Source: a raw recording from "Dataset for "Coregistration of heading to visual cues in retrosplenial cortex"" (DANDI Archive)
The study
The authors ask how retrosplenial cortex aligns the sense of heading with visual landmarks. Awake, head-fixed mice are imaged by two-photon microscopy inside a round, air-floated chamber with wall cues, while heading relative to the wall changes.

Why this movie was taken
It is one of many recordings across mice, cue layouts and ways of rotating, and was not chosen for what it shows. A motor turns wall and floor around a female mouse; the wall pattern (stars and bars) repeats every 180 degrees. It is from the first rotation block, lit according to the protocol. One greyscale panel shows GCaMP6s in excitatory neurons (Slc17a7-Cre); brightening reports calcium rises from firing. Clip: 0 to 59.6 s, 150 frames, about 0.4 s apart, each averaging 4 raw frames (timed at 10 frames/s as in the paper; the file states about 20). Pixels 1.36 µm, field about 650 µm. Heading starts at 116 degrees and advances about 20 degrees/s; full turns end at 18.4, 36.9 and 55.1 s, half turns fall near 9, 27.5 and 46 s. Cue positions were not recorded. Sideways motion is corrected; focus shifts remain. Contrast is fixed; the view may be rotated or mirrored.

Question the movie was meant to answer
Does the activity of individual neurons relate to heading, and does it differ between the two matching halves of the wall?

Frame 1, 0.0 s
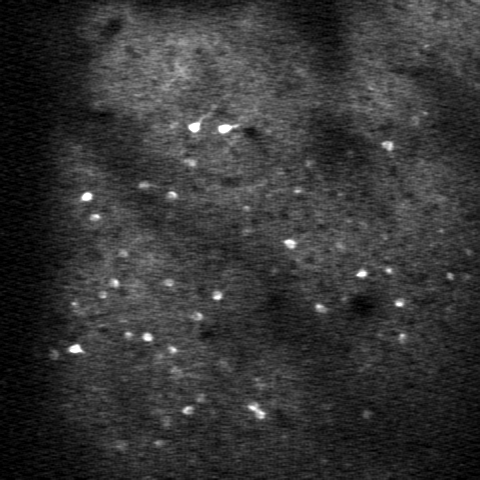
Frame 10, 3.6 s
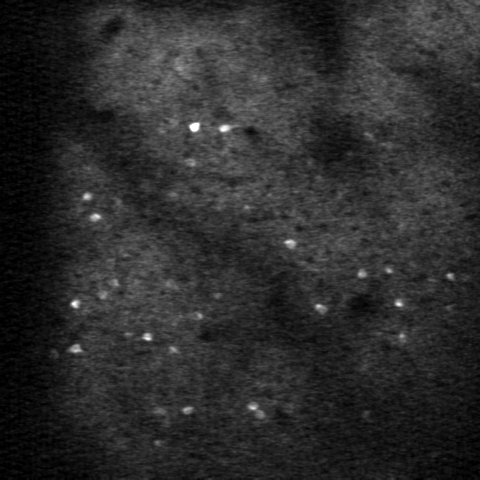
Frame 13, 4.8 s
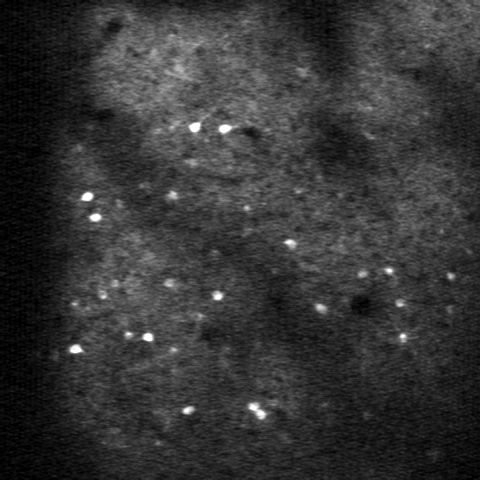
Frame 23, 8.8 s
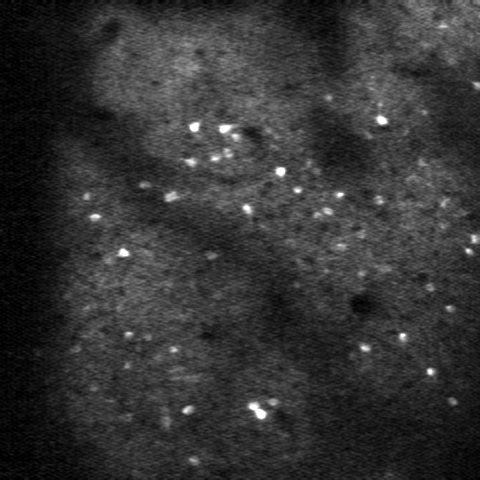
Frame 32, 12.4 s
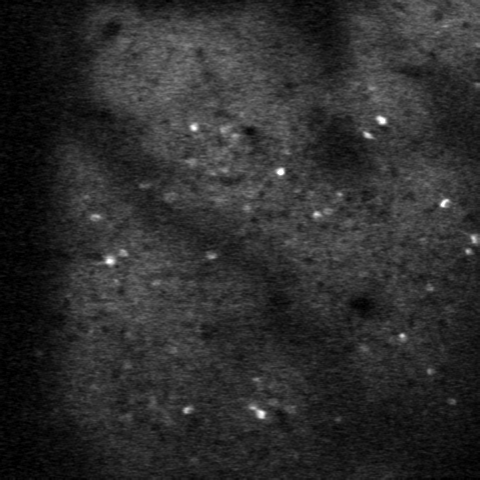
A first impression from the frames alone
Lulls and crowded phases of the population may recur about every half turn, even though different cells take part. The sparse phases in the sheets and notes fall near 3.6, 12.4-13.6, 21.6-23.6, 30.8, 40.4-40.8, 49.2-50.8 and 59.6 s, roughly 8-10 s apart. Folded at 180 degrees, most lie near 0-25 degrees. The crowded phases (about 0, 8.8, 16.8 weakly, 28.4, 37, 45.6 and 52.4 s) fold to about 65-130 degrees. On this reading the 52.4 s wave, which I treated as a counterexample to heading, fits a loose half-turn rhythm. The inference is that the repeating view could set how many cells fire without fixing which ones. Lulls at about 18, 25.2, 35.2 and 57 s do not fit, the phases were picked by eye after the fact, and arousal cycles, motor-linked movement or light leaking from the wall could also repeat twice per turn.

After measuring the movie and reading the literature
Slow activity swings, not shown to follow view
In one minute of mouse brain imaging the number of active cells rose and fell about once per half turn of the surroundings, but the match rests on six half turns and was not seen at the half-turn rate when the same mouse was turned twice as fast, so an ordinary slow fluctuation in activity is the likelier account.

The first reader suspected that retrosplenial activity thins and crowds about once per half turn of a wall repeating every 180 degrees, with different cells each time, and that the view sets how many cells fire.

What speaks against it comes first. The clip holds six half turns; slow noise produces as strong a peak somewhere between 7 and 12 s in 17% of surrogates. Several picked times are ordinary frames, and a deep lull at 35.2 s is off phase. The deciding tests, dark blocks, later blocks and behaviour, could not be run.

The swing itself is seen. Among 203 segmented cells the active fraction moves between 3.4% and 31%, with its largest slow component at 9.1 s against a half turn of 9.2 s (nominal p 0.02-0.03). Many cells carry it. Residual motion, focus texture and border light explain little of it, although the texture index does rise somewhat with onsets (r=0.34). Crowded phases share few cells: 15 of 203 join at least four of six, and cells show no half-turn repeat.

The best available test is speed. Turned twice as fast before a 180-degree wall, the same mouse shows nothing at its 4.5 s half turn (p=0.52). An effect of the main clip's size would have been found in 54-100% of simulated runs, depending on calcium decay and measure, and would look as weak as observed in at most 5.4%. That movie has some power near 9 s, clear in mean Z but not in active fraction, whose largest period is 15.5 s; nine seconds is also a full turn there, so this cannot show an internal rhythm. Across all six movies only three peak near 9 s; the others lie at 11, 15.5 and 26 s. One of five opened movies passes at the half-turn rate, and its wall is not stated to repeat.

The simplest account is slow population fluctuation without a proven fixed period, one stretch of which matched the half turn. The nearest opened paper links population rate at or below 0.1 Hz to pupil-indexed arousal in mouse prefrontal cortex; arousal is untested here.

One result favours the reader: all three 180-wall movies at ordinary speed share a preferred phase (uncorrected p 0.02-0.04), though one has almost no amplitude and the movie with an unstated wall shares the phase too. The source reports single cells with two peaks 180 degrees apart; I found no population-count cycle in the passages read. A short excerpt, not frame averaging, is the likeliest way the data could mislead. Nothing new is established.

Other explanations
1. The repeating view sets how many cells fire (about 15%). For: single-frequency p 0.02-0.03 in the main clip; phases 105, 84, 93 deg in 3 of 3 180-wall movies at 3 rpm, p=0.036-0.041 in active fraction, 0.022-0.026 in mean Z, uncorrected; neuropil 0.035/0.12; no clustering at 360 deg. Against: rec_16005623 has amplitude only 0.14; with the 6 rpm movie p is 0.166/0.078; rec_16005638, wall not stated to repeat, has the same phase (93 deg); no 4.5 s component at 6 rpm; no half-turn cell tuning in the main clip.
2. Chance alignment of a broad spectrum: included in the best explanation; 17% of surrogates.
3. A true ~9 s internal rhythm (a narrower form of the best explanation): 3 of 6 movies only; not established.
4. Full-turn response at 6 rpm: p360 0.029 (active fraction), 0.001 (mean Z), but 0.24 and 0.99 in the two 3 rpm movies of this mouse. Does not carry across speeds in this mouse; not excluded for that movie.
5. Cage or motor asymmetry locked to angle, acting on the mouse (about 5%): would fit the shared phase across walls, but predicts 4.5 s at 6 rpm; brain motion does not follow it (A180 0.18).
6. Light leak (<3%): border amplitude about 7% of tissue.
7. Focus or vasomotion (<7%): texture r=0.10 with activity but 0.34 with onsets; vessel/tissue r=0.06. In other movies vessel/tissue does follow activity (r -0.72 to 0.44). Different cells brightening argues against a global optical change.

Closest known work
Nearest opened for the best explanation: PMC6458908 (Okun 2019; keyword passages): in mouse prefrontal cortex population rate at <=0.1 Hz is highly coherent with pupil area, and neurons couple to it differently. Same timescale and population measure; different area and method, no rotation, and pupil was measured there but not here. What is left as new: nothing established; only the unconfirmed match to half turns.
PMC10082791 (source; opened, keyword passages): bimodal landmark cells before symmetric cues; per-cell trial-averaged tuning, not total activity.
PMC9761682 (opened, keyword passages): rat retrosplenial cells take on two- or four-fold environment symmetry; single cells, freely moving.
PMC7438634 (opened, keyword passages): retrosplenial two-photon imaging with strong locomotion modulation in light and dark and visual tuning; no periodic rhythm in what I read.
PMC10238096 (abstract only): cholinergic and noradrenergic axons track arousal and movement bouts.
PMC10781645 (abstract only): entorhinal ultraslow sequences, tens of seconds to minutes; slower.

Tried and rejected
Circular shift of heading alone: heading advances almost uniformly, so a shift barely changes amplitude except through the wrap; I added AR(2) surrogates, band-wide surrogates, block shifts, other movies' activity and cross-movie phase. Pooled phase over all five 3 rpm movies: active fraction p=0.202/0.079, mean Z 0.125/0.038. Population similarity by heading lag: no bump at 180 deg in the main clip (-0.06). Half-turn cell tuning: absent in the main clip, present in rec_16005638 (0.324, p=0.02), so the measure can find a case, though it may follow the population waves there. My first draft claimed the swing 'stays at nine seconds' at double speed; withdrawn, because the active-fraction peak there is 15.5 s.
Processing: averaging 4 raw frames smooths within 0.4 s and should not create a 9 s swing (inference); aliasing of heartbeat or breathing at the raw frame rate was not testable, but would move the tissue and residual motion is small. The 60 s excerpt (600 of 7550 raw frames) is the real risk: a short window makes a chance match easy. Rigid correction leaves focus shifts. The 10 versus 20 frames/s doubt rescales seconds but not turns.

